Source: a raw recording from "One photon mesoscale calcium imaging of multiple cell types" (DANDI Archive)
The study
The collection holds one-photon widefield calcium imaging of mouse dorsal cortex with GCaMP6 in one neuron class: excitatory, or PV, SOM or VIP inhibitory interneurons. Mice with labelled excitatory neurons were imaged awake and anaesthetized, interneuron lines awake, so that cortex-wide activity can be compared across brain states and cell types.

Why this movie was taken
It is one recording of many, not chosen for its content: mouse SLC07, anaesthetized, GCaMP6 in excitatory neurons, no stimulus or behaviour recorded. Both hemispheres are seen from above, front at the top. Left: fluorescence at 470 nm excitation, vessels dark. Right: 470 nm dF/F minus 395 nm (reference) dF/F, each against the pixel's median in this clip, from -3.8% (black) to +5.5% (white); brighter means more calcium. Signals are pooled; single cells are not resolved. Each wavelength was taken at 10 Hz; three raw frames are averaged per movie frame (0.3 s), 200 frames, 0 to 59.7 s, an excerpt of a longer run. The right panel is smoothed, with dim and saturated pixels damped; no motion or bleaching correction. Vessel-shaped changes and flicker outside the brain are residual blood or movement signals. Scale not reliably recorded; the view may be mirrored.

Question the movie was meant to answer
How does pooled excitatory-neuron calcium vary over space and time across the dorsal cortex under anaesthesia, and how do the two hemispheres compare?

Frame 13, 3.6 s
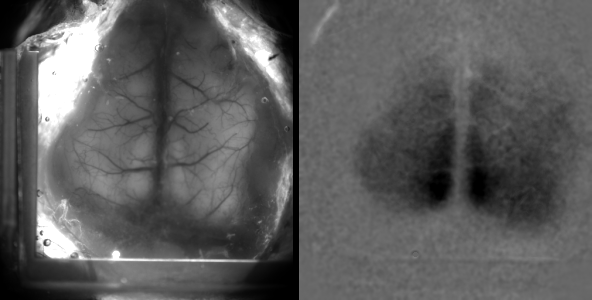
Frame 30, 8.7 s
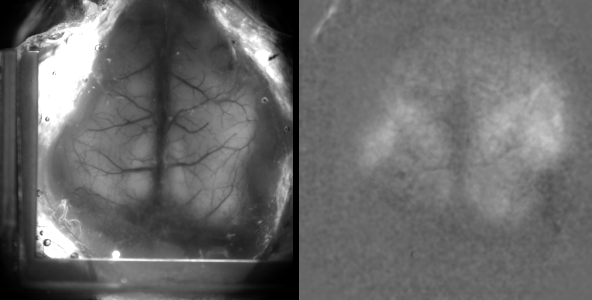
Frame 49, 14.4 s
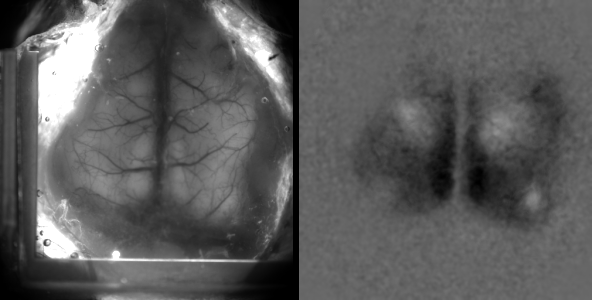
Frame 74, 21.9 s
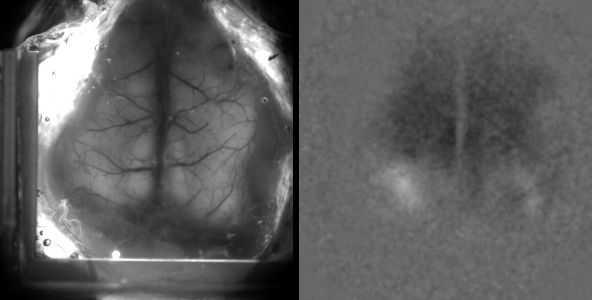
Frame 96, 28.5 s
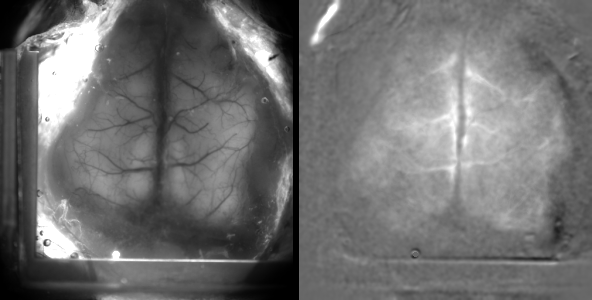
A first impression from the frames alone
Quiet states often begin in retrosplenial cortex, while recoveries begin at several sites: on- and off-transitions may start in different places. At 3.0 to 3.6 s the posterior retrosplenial pair falls first, while frontal and some lateral cortex stay raised; by 3.6 s the fall covers most of both hemispheres. At 36.0 s a small dip appears beside the midline in more anterior retrosplenial cortex, clearer on one side, and becomes a deep bilateral low by 36.6 s. Retrosplenial cortex also drops before the wider lows at 14.7 and 53.4 s. Recoveries more often begin elsewhere: central pair at 15.0, 40.2 and 59.7 s, visual cortex at 21.9 s, front first at 53.7 s, although retrosplenial cortex led at 24.9 s. In other work, up states usually have an identifiable origin and travel, whereas their ends are often described as more synchronous. A preferred site where shutdown begins would be worth explaining, for example by strong adaptation, local inhibition or withdrawal of anterior thalamic drive. Counter-evidence: the 20.1 to 20.4 s shutdown was not a simple inward sequence, and retrosplenial cortex has the largest swings, so it may only cross a visible threshold sooner.

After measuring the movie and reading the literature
Retrosplenial cortex dips deepest, not reliably first
In one anaesthetized mouse, a midline brain area (probably retrosplenial cortex) was the darkest area in 13 of 13 movement-free cortex-wide calcium falls but was first to fall in only 3 of those 13, so the claim that shutdowns start there and recoveries elsewhere is not supported.

Tests that could settle this, full-rate 10 Hz latencies and electrodes, cannot be run here. Those that could be run came out against the claim.

The first reader saw a paired posteromedial strip, probably retrosplenial cortex, darken first in an anaesthetized mouse, and proposed that cortical shutdown starts there and recovery elsewhere. The cited pictures are real: the pair is dark while the front is bright at 3.0-3.3 s, and a one-sided dip at 36.0 s becomes bilateral. Raw 470 nm shows the same falls, so the reference subtraction did not make them. Two of these sequences follow movement directly and a third within about two seconds.

The order does not generalise. The strip is deepest in 13 of 13 movement-free falls but first in 3 of 13, no more than chance, and first in 3 of 9 rises. Scaled to its own variance, its posterior part falls 64±68 ms after the median of other regions. Its lead by correlation is 5 ms (-26 to 34) for falls and 6 ms for rises, while an injected 100 ms lead is read back as 88 ms. Lag maps are near zero everywhere.

Depth offers an explanation: at a deep shared threshold the strip is first in 3 events against 1, and after scaling in 0 against 2. These counts are small, and at a shallow shared threshold it is not first even unscaled (1 against 3). The 36.0 s event does begin there. So the amplitude account is the best supported in this movie, not proven.

Other mice qualify this. In anaesthetized SLC13 the strip is first in 12 of 19 falls, above chance, with a 40 ms lead (25 to 107); in awake SLC06 in 11 of 21. But it is first about as often or more at rises (11 of 19; 19 of 26), and no fall-minus-rise difference is significant in 5 of 5 movies. That fits a partly independent, faster rhythm better than a shutdown site: the posterior strip has the highest fast-power share in 5 of 5 movies, the anterior in 3 of 5. Being deepest is specific to SLC07 among these movies.

Averaging to 0.3 s could hide a lead of tens of ms; published rat onsets spread in about 54 ms (PMC7835516). The nearest paper, PMC11116703, already reports retrosplenial prominence under anaesthesia. I found no area-by-area comparison of shutdown order in print, and this movie does not establish one. Mechanism, area identity and down states are untested.

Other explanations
1. RSC follows partly its own faster rhythm and is therefore early at some transitions of either sign (about 50% as a contributor; compatible with the above). For: the posterior part has the highest fast-power share in 5 of 5 movies; in SLC13 and awake SLC06 it is early at falls (-121, -245 ms) and at rises (-192, -244 ms). Against: the anterior part is highest in only 3 of 5 (not SLC06 anaesthetized or awake); no mean lead in SLC07.
2. True shutdown site with a different recovery site (about 6%). For: frames 121-123; SLC13 lagged-correlation lead at falls 40 ms [25, 107] with rises 11 ms [-19, 336]; 12 of 19 SLC13 falls led by RSC. Against: 11 of 19 SLC13 rises also led by RSC; no fall/rise difference in 5 of 5 movies; SLC07 lead 5 ms.
3. Uneven decay of movement-linked brightening made the 3.0 and 36.0 s sequences (about 35%, those events only). For: movement frames just before. Against: the 14.7 s low has no movement.
4. Haemodynamic residue (about 5%). Against: fast bilateral patches, not vessel-shaped, and present in raw 470 nm. The separate 395 nm trace is not available, so this is not excluded directly.

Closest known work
Nearest: PMC11116703 (opened): widefield jRCaMP1b in mice under isoflurane; retrosplenial components are most prevalent and most mutually correlated in deep anaesthesia, and one follows the global mean closely. Same: retrosplenial prominence in cortex-wide ups and downs. Different: it counts component occurrence, not dip depth; no on/off latencies in the passages read.
PMC7835516 (opened in part): rat isoflurane burst suppression; onsets focal and variably placed, spreading in about 54 ms. Same: recoveries start at many sites. Different: a word search found no offset analysis; 40-120 Hz.
PMC5401891 (opened by search words): mouse voltage imaging, motifs including somatosensory to retrosplenial. Different: depolarizing waves.
PMC3704866 (opened in full): rat V1, on- and off-transitions ordered differently across layers. Different: layers, not areas.
Left as new: nothing established; only the unproven small fall lead in SLC13.

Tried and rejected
Cannot be run here: latencies at full 10 Hz, electrodes, atlas registration, separate 395 nm trace. Run: half-amplitude latencies; first-region counts against chance; lagged correlations with block bootstrap; lag maps; thresholds at four depths, shared and scaled; shuffled matching; raw 470 nm check; movement exclusion; injected-lead control.
Could processing produce it? Three-frame averaging hides leads of tens of ms and could hide a true order; it cannot create RSC-first frames by itself. Subtracting 395 nm did not create the falls. Display clipping of posterior RSC (14 frames) can shift half-amplitude times. One-photon pooling blurs borders. A 60 s excerpt gives few events.
Rejected: 'RSC has the largest swings' as a general claim; other regions swing as much or more in SLC06 anaesthetized, SLC13 and awake SLC06.
Limits: regions placed by eye; event latencies scatter by about ±60 ms; SLC06 anaesthetized has 3 clean falls; bootstrap intervals are wide in awake movies; the fall and rise measures disagree somewhat by method (SLC06 anaesthetized: 31 ms rise lead by correlation, -161 ms by events, 6/7 first). The SOM movie was not opened.

